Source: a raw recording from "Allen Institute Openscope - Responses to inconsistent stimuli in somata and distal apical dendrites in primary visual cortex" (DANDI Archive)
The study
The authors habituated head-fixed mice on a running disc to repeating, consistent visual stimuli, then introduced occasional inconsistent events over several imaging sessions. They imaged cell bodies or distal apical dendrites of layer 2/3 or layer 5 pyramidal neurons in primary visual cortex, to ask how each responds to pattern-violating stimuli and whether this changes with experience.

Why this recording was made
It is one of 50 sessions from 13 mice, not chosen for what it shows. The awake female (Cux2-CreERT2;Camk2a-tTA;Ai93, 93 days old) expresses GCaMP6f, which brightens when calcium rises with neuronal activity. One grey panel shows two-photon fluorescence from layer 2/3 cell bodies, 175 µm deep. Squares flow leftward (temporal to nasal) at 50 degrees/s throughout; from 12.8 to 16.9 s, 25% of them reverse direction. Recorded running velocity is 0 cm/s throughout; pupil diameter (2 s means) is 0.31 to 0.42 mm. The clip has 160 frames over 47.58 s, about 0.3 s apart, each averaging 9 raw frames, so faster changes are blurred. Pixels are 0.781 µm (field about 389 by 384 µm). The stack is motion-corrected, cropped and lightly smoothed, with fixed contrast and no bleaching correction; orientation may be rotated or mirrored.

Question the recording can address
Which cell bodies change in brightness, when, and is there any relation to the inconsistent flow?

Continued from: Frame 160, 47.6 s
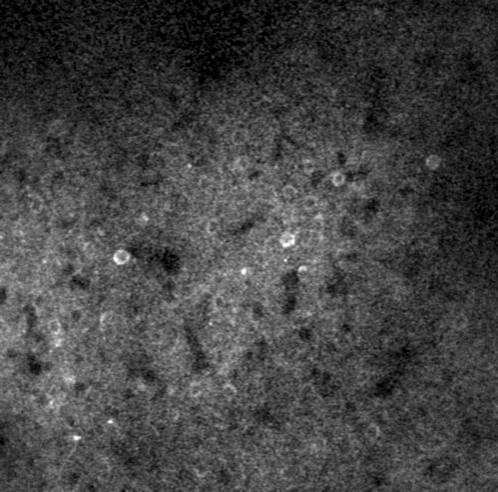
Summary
Layer 2/3 pyramidal neurons combine visual drive with local and top-down input. Spiking admits calcium, which GCaMP6f reports as somatic brightening that fades as calcium is cleared. In this still, awake mouse, activity was sparse and mostly staggered throughout, with most somata near baseline.

The crescent-like neuron dominated. It burst under consistent flow (about 1.8–3.0, 4.5–5.7 and 6.9–8.1 s), twice during the reversal (12.9–15.0 and 15.9–16.8 s), and again afterwards (19.8–21.5, 27.8–32.3 and 43.7–46.4 s). Its plateaus probably reflect continued spiking, though sensor saturation could prolong them. It was quiet from about 33 to 43.4 s and faint again at 47.6 s.

Other neurons took shorter turns: the upper-middle cell at 1.8–2.1, 29.6–31.1, 37.1, 38.6 and 40.7 s, a right-hand cell at 17.7, 38.3 and 43.1–43.4 s, and a lower-middle cell at 31.4 s. The central ring stayed bright, probably from high resting fluorescence, but it also fired one strong burst at 23.3–25 s, peaking at 24.2 s with short processes lit. Several cells were briefly active together at 0.6, 13.8, 18.0, 31.1 and 43.7 s.

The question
Partly answered. The movie shows which somata change and when, but not a clear relation to the inconsistent flow. During the reversal, the crescent-like neuron, a lower-right ring (13.5 s), the soma beside the large vessel-like gap (13.8–14.1, 15.9–16.2 s) and a left-edge soma (16.2 s) brightened. The crescent-like cell's timing matched the reversal closely, but these were weaker than its bursts under consistent flow. The vessel-side soma is the best candidate: it was quiet before the reversal and fired twice during it, yet it fired as strongly at 43.4 and 47.6 s. About ten structures were bright at once at 13.8 s, but as many or more were at 0.6 and 31.1 s, and the average number was similar before, during and after the reversal (3.3, 3.6 and 2.8 a frame). In this animal's first session the same count rose about threefold during the reversal, so a broad rise would have been seen here; the pupil also widened in that session, so arousal may have contributed. One reversal per recording cannot exclude weak or cell-specific responses, or show an effect of experience; repeated trials with neuropil-corrected traces are needed.

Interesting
1. The crescent-like neuron fires recurring, prolonged bursts, then pauses for about 10 s under the same flow. It may be tuned to this flow, receive recurrent or top-down drive, or be unusually excitable. Epileptiform events occur in some GCaMP6 lines but were rare in this genotype (one of seven mice, PMC5604087), and they are network events rather than one cell bursting. The recurrence is clear; the cause is unknown. Grey-screen recording, tuning tests and targeted patch recording would separate these.

2. Its dendrites light up over about 30–40 µm at 31.1 s, yet only stubs remain at 31.4 s while the soma stays full. Fainter versions appear at 4.5 and 20.6 s. Backpropagating spikes followed by faster dendritic clearance would fit. I am moderately confident, because a focus shift may contribute. Fast volumetric imaging with somatic recording would test it.

3. The lower-middle neighbours, about 30 µm apart, fire separately: the right-hand cell at 9.0, 40.4 and 46.1 s, the left-hand at 1.2–1.5, 6.3 and 31.4 s. Different inputs or tuning could cause this; preferences in mouse visual cortex are largely intermixed, with only weak local clustering (PMC4974656). I am fairly confident of the separation, but not the cause. Tuning maps, noise correlations and paired recording would test it.

